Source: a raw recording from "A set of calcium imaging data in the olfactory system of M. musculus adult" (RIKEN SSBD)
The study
Two-photon GCaMP imaging of olfactory sensory neurons and of mitral/tufted (M/T) cells in living adult mice under controlled nasal airflow. Across the collection, airflow rate, odor, dilution and periodic versus continuous airflow are varied.

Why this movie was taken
It is one trial of a concentration series that also includes no-odor blanks. The mouse is tracheotomized, with artificial sniffing at one cycle per 0.6 s (inferred). GCaMP3 reports calcium in M/T cells of the olfactory bulb (dendrites in glomeruli, inferred). The odor, valeraldehyde 1:900, is inferred from the file label. Stimulus times were not recorded; onset is put at about 55 s (about 7 s into the movie), inferred from signals in sampled trials of the series, so it is not an independent time. Both panels show the same 509 x 24 µm strip, 0.66 µm per pixel, enlarged 3x. Top: fluorescence (gray). Bottom: dF/F against the 48-53 s mean, blurred by 4 µm: black no change, red +30%, yellow +80%, white +150% or more (clipped), blue -25%, cyan -50%. 207 frames, 0.106 s apart, each the mean of 3 scans, cover 48.0-69.8 s of a 73 s recording. No motion or bleaching correction.

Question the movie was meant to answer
Does M/T-cell fluorescence change during this odor trial and, if so, where along the strip, when, and with what relation to the sniff cycle?

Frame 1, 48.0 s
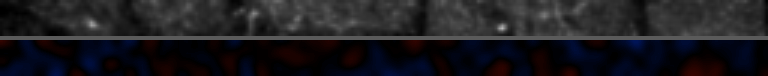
The mitral and tufted (M/T) cells here are at rest, awaiting odor. These output neurons of the olfactory bulb probably appear in this strip as apical dendritic tufts within glomeruli: GCaMP3 gives a mottled, neuropil-like glow with a few brighter spots and fine processes, perhaps dendrites or small cell bodies. The dark gaps crossing it may be blood vessels or borders between glomeruli.

From other work, each glomerulus collects axons from sensory neurons expressing one odorant receptor. Their glutamate excites M/T dendrites, calcium enters through voltage-gated channels and glutamate receptors, and GCaMP3 brightens. Periglomerular and other interneurons shape or suppress this output, so an odor can raise calcium in some glomeruli and lower it in others. Airflow alone can also entrain M/T cells, partly because many sensory neurons are mechanosensitive. Tracheotomy separates nasal flow from breathing, so artificial sniffs of about 0.6 s set the rhythm on which valeraldehyde will probably act.

At present, dF/F shows only faint, scattered rises and falls, in patches that fill no glomerulus-sized territory. That fits photon noise plus perhaps small spontaneous or sniff-linked fluctuations, which one frame cannot separate. Because this frame belongs to the baseline window, near-zero change means typical resting calcium, not silent cells.

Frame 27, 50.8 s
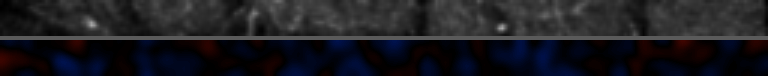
M/T dendrites are not steady before the estimated odor onset: their resting signal already pulses about once every 0.6 s, the artificial-sniff period. The end territory with the bright spot and oblique process swings by about ±5% in each cycle, the territory with the fine branching processes by about ±4% nearly in step, and the middle neuropil by about ±3% in roughly the opposite sense. The largest cycle, at 49.4 s, lifts the end territory by about +11% on average and nearly +20% in patches, and is over within 0.3 s. By 50.8 s all are near baseline.

Airflow alone could drive this, since M/T GCaMP3 signals carry power at the breathing frequency even before odor [PMC4429559], and sensory neurons respond to the rhythmic movement of air [PMC7378796]. A blank trial of this series shows the same pulse with the same opposition between territories, so it does not depend on odor. However, rising and falling in step or in opposition is also what a slight focus shift with each air pulse would give. Sideways movement is only about 0.1 µm, but movement in depth cannot be seen. An odor response must exceed or outlast these swings.

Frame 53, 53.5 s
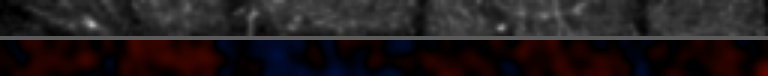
M/T dendrites still show only the resting 0.6 s pulse. The end territory peaks near 51.2, 51.8, 52.3 and 53.0 s, the branching territory at nearly the same moments, and the middle neuropil about a third to half a cycle away, near 50.9, 51.5, 52.0, 52.7 and 53.3 s, which is why neighbouring territories seem to alternate. Swings stay within about ±8%. At 53.5 s the territory beside the end one is weakly raised, by about +5%, no more than other swings.

Glomeruli tuned to different sniff phases, or inhibiting one another through interneurons, could alternate this way. A small focus shift with each nasal air pulse is at least as likely, because all the larger swings move together or nearly opposite, as a single back-and-forth movement would make them, and because a blank trial has the same pattern. The regular 0.6 s spacing points to nasal airflow rather than independent breathing as the source. Nothing yet resembles a sustained odor response.

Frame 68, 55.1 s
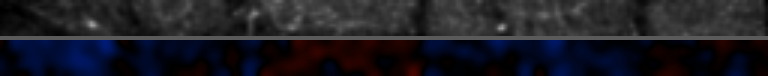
M/T dendrites have reached the estimated odor onset with no sustained calcium response, only the resting 0.6 s pulse. The end territory with the bright spot peaks near 53.6, 54.1 and 54.8 s and falls from about +6% to -6% by 55.1 s; the branching territory follows it, while the middle neuropil does roughly the reverse.

That fall takes about 0.3 s, simply half a sniff cycle. Its speed does not decide between calcium and movement: GCaMP3 releases calcium with a half-time near 0.13 s at body temperature in solution [PMC4630588], although M/T signals in living mice return more slowly [PMC4429559]. The shared timing across territories still fits slight movement through the focal plane with each air pulse. The territory beside the end one reaches about +6 to +7% near 53.6 and 54.1 s but returns to baseline between them, so this too is a pulse rather than slow calcium.

Valeraldehyde may not have arrived, or receptor transduction may not yet have driven the M/T cells.

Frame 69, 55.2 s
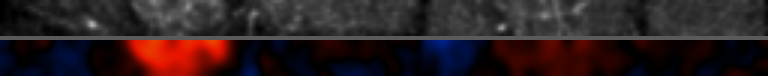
M/T dendrites in the territory beside the end one now show the first strong calcium rise of the trial, probably the start of a valeraldehyde response. From slightly below baseline at 55.1 s, GCaMP3 fluorescence climbs within one frame to about +25% on average and nearly +40% in its brightest part, filling a patch about 60 µm wide, within the size range of a mouse glomerulus (median effective diameter about 78 µm [PMC12686850]). Its sharp edges fit the glomerular plan: sensory axons sharing one receptor excite sister M/T tufts together, and those tufts reinforce one another electrically and through shared glutamate.

So fast a rise suggests large, synchronized calcium entry, since GCaMP3 responds slowly to small calcium steps [PMC4429559]. Focus shift might contribute, but the adjoining end territory stays near or slightly below baseline, and in a blank trial this glomerulus stays flat at the same moment, so movement is a poor explanation. The branching territory's weaker rise, about +7%, is still within its earlier range. Persistence or repetition at about 0.6 s would separate an odor response, possibly sniff-locked, from a single burst.

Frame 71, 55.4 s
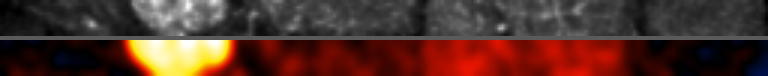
The glomerulus beside the end territory is now strongly active, its mean dF/F climbing from about +25% to +75% at 55.3 s and beyond +100% by 55.4 s, approaching +150% in places. This far exceeds every baseline swing, so an M/T response to valeraldehyde is now the best explanation. The rise over successive frames probably reflects continued spiking and calcium entry across sister tufts, plus GCaMP3's lag. Bright clumps between darker gaps suggest dendritic tufts interleaved with unlabelled axons and other processes.

The branching territory responds second. It reaches about +18% at 55.3 s and +21% at 55.4 s, more than twice its largest resting swing and well above anything it does in a blank trial, so movement alone no longer explains it. Its inward neighbour follows at 55.4 s, going in one frame from baseline to about +24%, and the middle neuropil begins with about +11%. Receptor affinity, odor arrival or inhibition could set this order. Both end territories stay near baseline, arguing against a general brightness change. All this falls within one sniff period.

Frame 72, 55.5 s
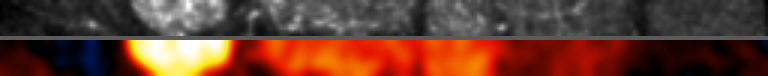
M/T dendrites in the middle neuropil now clearly join the response, 0.2-0.3 s after the first glomerulus. Their GCaMP3 signal jumps in one frame from about +11% to +40%, far past the earlier swings, while the branching territory's inward neighbour goes from about +24% to +45%. The middle neuropil spans about 120 µm, so it may hold a large glomerulus or more than one. Valeraldehyde could drive these glomeruli through less sensitive receptors, whose sensory axons take longer to bring M/T cells to threshold. Later arrival of odor at their part of the epithelium, or inhibition that delays firing, could give the same lag.

The branching territory instead slips from about +21% to +17%, so its early response is already easing, or the resting pulse is entering its low phase there. That pulse moves the middle by only a few percent and cannot account for its rise. The first glomerulus averages about +113%, with parts at or near the clipped ceiling, so its peak is partly hidden. Tissue around the end territory's bright spot stays slightly below baseline. The recruitment still falls within one sniff period.

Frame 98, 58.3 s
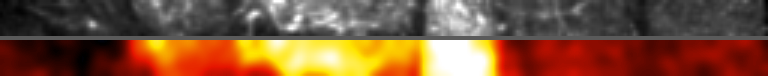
The odor response spreads on the second sniff and is now shifting between glomeruli. The middle neuropil pauses near +50% until 55.8 s, then steps to about +120% by 56.1 s; the branching territory's inward neighbour climbs to about +140%, clipped in places. From there both rise and fall every 0.6 s. The middle peaks at 56.1, 56.8, 57.4 and 57.9 s with swings of about ±15%, some five times its resting pulse, so sniff-driven calcium probably rides on a sustained plateau. The first glomerulus, near the ceiling until about 56.5 s, declines with a shoulder at each sniff to about +44% by 58.3 s while adjacent tufts stay bright. Sensory-neuron adaptation, presynaptic inhibition or lateral inhibition could be reducing its drive.

The branching territory, after its early response, pulses upward from about +10%, peaking near +20% at 57.7 and 58.3 s, and the far end rises slowly to similar levels. Both exceed anything in a blank trial, so they are weaker, slower odor responses.

Tissue around the end territory's bright spot sinks by about 6-8% on cycle average, to about −15% in patches, and recovers briefly near 58.3 s. A blank trial has an even deeper dip at this time. Valeraldehyde is therefore not its cause; a change in airflow, or slight movement, is more likely than odor-driven inhibition.

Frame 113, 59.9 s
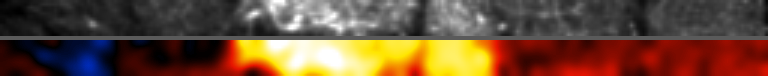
M/T dendrites in the first glomerulus stop responding while later-recruited glomeruli stay active. GCaMP3 there falls from about +44% at 58.3 s to +25% at 58.6 s, holds through one sniff, and reaches about +5% by 59.9 s, a rate compatible with sensor decay after firing drops. The middle neuropil remains strongly raised, which needs continuing calcium entry, so the first glomerulus's loss probably reflects local adaptation or inhibition rather than simple odor removal.

The other glomeruli fire with the sniff. The branching territory's inward neighbour peaks at 58.4, 58.9 and 59.5 s, and the middle follows about 0.2 s later, at 58.6, 59.2 and 59.7 s. Swings reach nearly ±20% of resting fluorescence, against ±2-3% at rest. A common focus shift would move territories together or exactly opposite, so this intermediate lag favours different sniff phases of M/T activity, with movement adding at most a part.

The branching territory pulses up to about +20-24%, slightly ahead of its neighbour, and the far end holds near +16%; both are slowly strengthening. The end territory again sinks, by about 6% on cycle average. It does so more deeply in a blank trial, so odor-driven inhibition is not needed to explain it.

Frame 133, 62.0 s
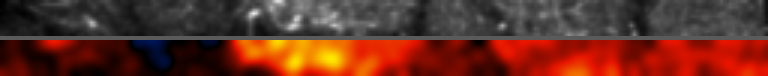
M/T dendrites in the branching territory's inward neighbour shut down while the middle neuropil keeps responding. GCaMP3 in the neighbour still peaks with the sniff at 60.2 s (about +133%) and 60.8 s (about +125%), but the next peak fails: it falls from about +85% at 61.2 s to +34% at 61.7 s and +13% at 62.0 s, a smooth fall that fits sensor decay after firing stops. The middle keeps pulsing every 0.6 s, peaking at 60.4, 61.0 and 61.7 s, with its peaks declining from about +110% to +90%; at 62.0 s it is in a trough near +47%, not at an end.

The branching and far-end territories now reach their strongest signals of the trial so far, near +30% at 60.6 and 61.9 s and +34% at 61.7 s. These slow, late rises are absent from a blank trial, so weakly driven glomeruli, or M/T dendrites running through this tissue, are still being recruited.

The end territory's dip lifts abruptly between 61.0 and 61.4 s. A blank trial shows the same recovery slightly later, so it probably marks the stimulus airflow switching off. The neighbour's collapse at this time may then reflect odor offset, though adaptation or local inhibition is possible.

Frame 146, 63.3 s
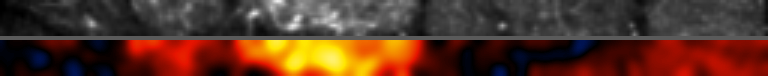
M/T dendrites in the middle neuropil remain active and follow each sniff. GCaMP3 there peaks at 62.2 and 62.8 s near +80% and dips to about +47%, +50% and +41% at 62.0, 62.5 and 63.1 s, a 0.6 s rhythm on a sustained plateau. The fall from peak to trough takes about 0.3 s. GCaMP3's own calcium release can be that fast in solution [PMC4630588], so the speed alone does not require movement, but the end territory moves oppositely, and some focus shift may add to the swing. The branching territory's inward neighbour stays near baseline.

The branching territory makes its last strong peak, about +29%, at 62.4 s, then falls to a few percent by 63.3 s; the far end begins to fade from about +31% to +19%.

In the first glomerulus, a small sniff-timed rise to about +11% at 62.8 s subsides and is followed at 63.3 s by about +20% on average and +30% in its brightest part. It stayed flat during the middle's 62.2 s peak, so movement alone fits poorly. Released inhibition, a rebound after the odor, or recovered sensory drive could be reactivating it, but the rise is still small and needs confirmation.

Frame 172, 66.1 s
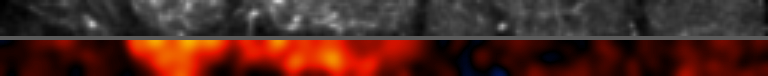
M/T dendrites in the first glomerulus are firing strongly again, in a second phase that grows with each sniff. GCaMP3 there peaks every 0.6 s, at about +33% at 63.5 s, then +48%, +53%, +58% and +57% near 64.1, 64.6, 65.2 and 65.9 s, and dips between them to about +16% rising to +29%. The rhythm is much larger than this glomerulus's resting pulse of about ±2%, and at rest it moved with the end territory, whereas it now moves opposite to it. A focus shift acting on the same tissue should not reverse sign, so sniff-driven calcium is the better reading.

The middle neuropil peaks almost in step with the first glomerulus, but its peaks decline slowly from about +75% to +58%, so the growth is specific to the first glomerulus. The branching territory's inward neighbour stays near baseline apart from weak pulses; lost inhibition from it could have released the first glomerulus. A post-odor rebound or recovered receptor drive is equally possible without a known odor offset; off responses occur among other cells around glomeruli [PMC3578271].

The branching territory's odor response fades to baseline by about 64.9 s, and the far end sinks more slowly to about +10%.

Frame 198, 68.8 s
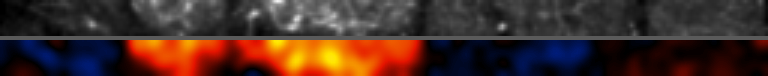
M/T dendrites in the first glomerulus and middle neuropil are still active and still pulse with every 0.6 s sniff, but the first glomerulus's second phase is waning. Its successive peaks fall from about +54% at 66.4 s to +47%, +40%, +36% and +32% at 68.8 s, while the middle's peaks stay near +50% throughout. Troughs in the first glomerulus also sink, from about +25% to +14%. Because the two share the same sniff timing but diverge in size, focus alone does not easily explain the decline. Adaptation or local inhibition could be reducing the first glomerulus's drive while the middle's persists.

The end territory dips by about 5-7% at each of these peaks and rises between them, as it does against the middle before odor and in a blank trial. Slight movement with each air pulse therefore probably persists beneath the neural rhythm, and inhibition from the active glomeruli is not needed.

The branching territory's neighbour rises briefly at 66.4 s, to about +14%, with weaker pulses afterwards. The branching territory settles 2-5% below baseline from about 67.0 s, possibly weak suppression, but within the size of earlier swings. The far end is nearly back to rest.

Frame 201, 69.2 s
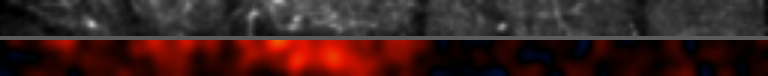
M/T dendrites in the first glomerulus and middle neuropil lose calcium signal together as drive drops between sniffs. From 68.8 to 69.2 s, mean GCaMP3 falls smoothly from about +32% to +11% in the first glomerulus and from about +49% to +21% in the middle, which still keeps a raised plateau.

A fall lasting about 0.3 s is half of a 0.6 s sniff. The excess more than halves in that time; GCaMP3 can release calcium this quickly in solution [PMC4630588], though M/T signals in living mice usually return more slowly [PMC4429559], so a contribution from movement is plausible but not required. Meanwhile the end territory climbs from about −5% to +6%, its usual opposite swing, which it also makes against the middle without odor, and the branching territory's slight dip fades. That suggests a small shift with each air pulse rather than inhibition lifting.

Similar troughs recovered in every earlier cycle, so this does not show that the response is ending.

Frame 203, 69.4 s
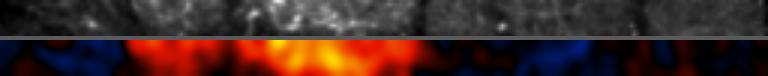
M/T dendrites in the middle neuropil and first glomerulus regain calcium signal as the next sniff renews their drive, as after every earlier trough. The middle leads: its mean GCaMP3 climbs from about +21% at 69.2 s to +31% at 69.3 s and +45% at 69.4 s, right up to the dark border gap. The first glomerulus stays near +11% at 69.3 s before reaching about +20%, lower than at the previous sniff, so its second phase keeps waning.

This rise continues a 0.6 s rhythm that matches the inferred sniff period. The slight lead of the middle, well under 0.1 s, fits different drive to the two glomeruli, but one frame is a weak basis.

The branching territory dips by about 4% by 69.4 s, and the end territory goes to about −4%. Both lie within the resting range, and the end territory's dip is its usual swing opposite the middle, which also occurs without odor. Slight movement explains it at least as well as recruited inhibition.

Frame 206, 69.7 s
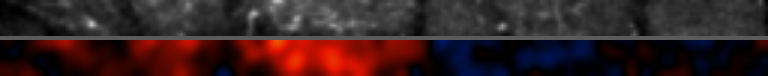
M/T dendrites in the middle neuropil and first glomerulus lose signal again, completing another sniff cycle on top of activity that still persists. The middle holds at about +45% through 69.5 s, eases to +32% at 69.6 s and reaches +22% at 69.7 s, while the first glomerulus goes from about +23% to +10%. Peaks near 68.8 and 69.4-69.5 s lie about 0.6 s apart, continuing the rhythm of the inferred sniff.

Firing probably pauses between sniffs. The middle loses about a third of its excess in the last 0.1 s, which is within the rate at which GCaMP3 can release calcium in solution [PMC4630588], although M/T signals in living mice usually recover more slowly [PMC4429559]. The end territory meanwhile swings from about −5% to +6%, as it did at the 69.2 s trough, so slight tissue movement probably shapes part of this rhythm. That swing is the same size as in a blank trial, whereas the middle's is several times larger than there. The branching territory and its neighbour dip only mildly, within baseline range.

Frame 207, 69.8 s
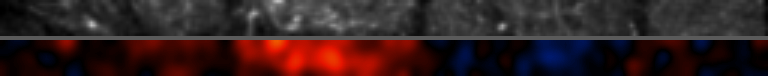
M/T dendrites in the middle neuropil keep their raised calcium as the movie ends, while the first glomerulus sinks close to rest. In 0.1 s the middle stops falling and holds at about +21%, in the trough of a sniff cycle, whereas the first glomerulus slips from about +10% to +6%. A last-frame change this small could be sensor decay with little renewed drive, or flicker. The end territory is also returning toward baseline, and the branching territory's slight dip stays within its resting range.

Over the trial, M/T fluorescence clearly changes: the first glomerulus responds, pauses and responds again; the middle neuropil stays active; the branching territory's neighbour responds only for several seconds; and the branching and far-end territories rise weakly and late. A blank trial shows none of these responses, so valeraldehyde probably drives them, while adaptation and inhibition may shape their timing. The responses rise and fall with the 0.6 s sniff far more strongly than at rest. A small pulse of the same period is present without odor, so part of the rhythm may be airflow or movement, and the preferred sniff phase stays unknown without an airflow record.

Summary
Mitral and tufted (M/T) cells receive glutamate from sensory axons sorted by receptor into glomeruli, while interneurons shape their output; GCaMP3 reports the resulting calcium. From 48.0 to 55.1 s, M/T dendrites showed only a small pulse at the 0.6 s sniff period, as in a blank trial. At 55.2 s one glomerulus, beside the end territory, switched on, and by 55.4 s it exceeded +100%. The branching territory followed weakly at 55.3 s, its inward neighbour and the middle neuropil from 55.4 s, and these two stepped up again on the second sniff, by 56.1 s. The first glomerulus was back near baseline by about 59.9 s with the other two still bright. The branching and far-end territories rose slowly, peaking near +30% between 60.6 and 62.4 s. The neighbour collapsed between 61.2 and 62.0 s. From 63.3 s the first glomerulus reactivated, growing to about +58% at 65.2 s, then waned to about +6% by 69.8 s. The middle, pulsing with each sniff, stayed raised throughout. Probably adaptation and inhibition between glomeruli shaped this sequence on top of valeraldehyde drive.

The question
Largely yes. M/T fluorescence clearly changes, and where and when are well resolved: compare 48.0 s (rest), 55.2 s (first glomerulus alone), 59.9 s (middle and neighbour, first glomerulus silent), 61.7 s (far end and branching near their strongest), 68.8 s (first and middle) and 69.8 s (mainly middle). In a blank trial these territories stay within about ±8%, so an odor response is the best explanation; the odor's name and a true latency still rest on inferred labels and times. The sniff relation is also visible: from about 56 s the active glomeruli peak every 0.6 s to the end of the movie. The middle swings by about ±15-19%, against ±2-3% at rest and in the blank, and between 57.7 and 60.8 s the neighbour leads it by about 0.2 s. A common focus shift would not give that lag. A small pulse of the same period exists without odor, so movement or airflow may add to the rhythm, and without an airflow record the preferred sniff phase is unknown.

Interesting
1. *Pause and second phase.* The first glomerulus falls silent while its neighbours are active, then reactivates about 2 s after the branching territory's neighbour collapses, growing over five sniffs. The collapse may mark odor offset, since the end territory's dip lifts at about that time here and in a blank. A post-odor rebound or released inhibition could reactivate it. The two phases are near certain, the mechanism is a guess. Test with repeats at known odor offset, sensory-axon imaging and interneuron silencing.

2. *Staggered recruitment and sniff phase.* The middle neuropil starts 0.2-0.3 s after the first glomerulus, needs a second sniff to reach its plateau, yet lasts longest; the branching and far-end territories peak weakly 5-7 s after onset. Late need not mean weakly tuned. Receptor affinity, odor arrival or inhibition could set delay and phase. The order is fairly sure, the cause open. Test across dilutions and sniff rates, with a faster indicator and recorded airflow.

3. *A dip that is not odor inhibition.* The end territory sinks by about 5-8% from 55.6 to 61.2 s, which could look like lateral inhibition from active glomeruli. A blank trial shows a deeper dip over nearly the same period, so the stimulus airflow, or a movement it causes, is the more likely source. Confidence that odor is not required is fairly high, though it rests on one blank. Test with more blanks, constant total flow and an inert structural marker.

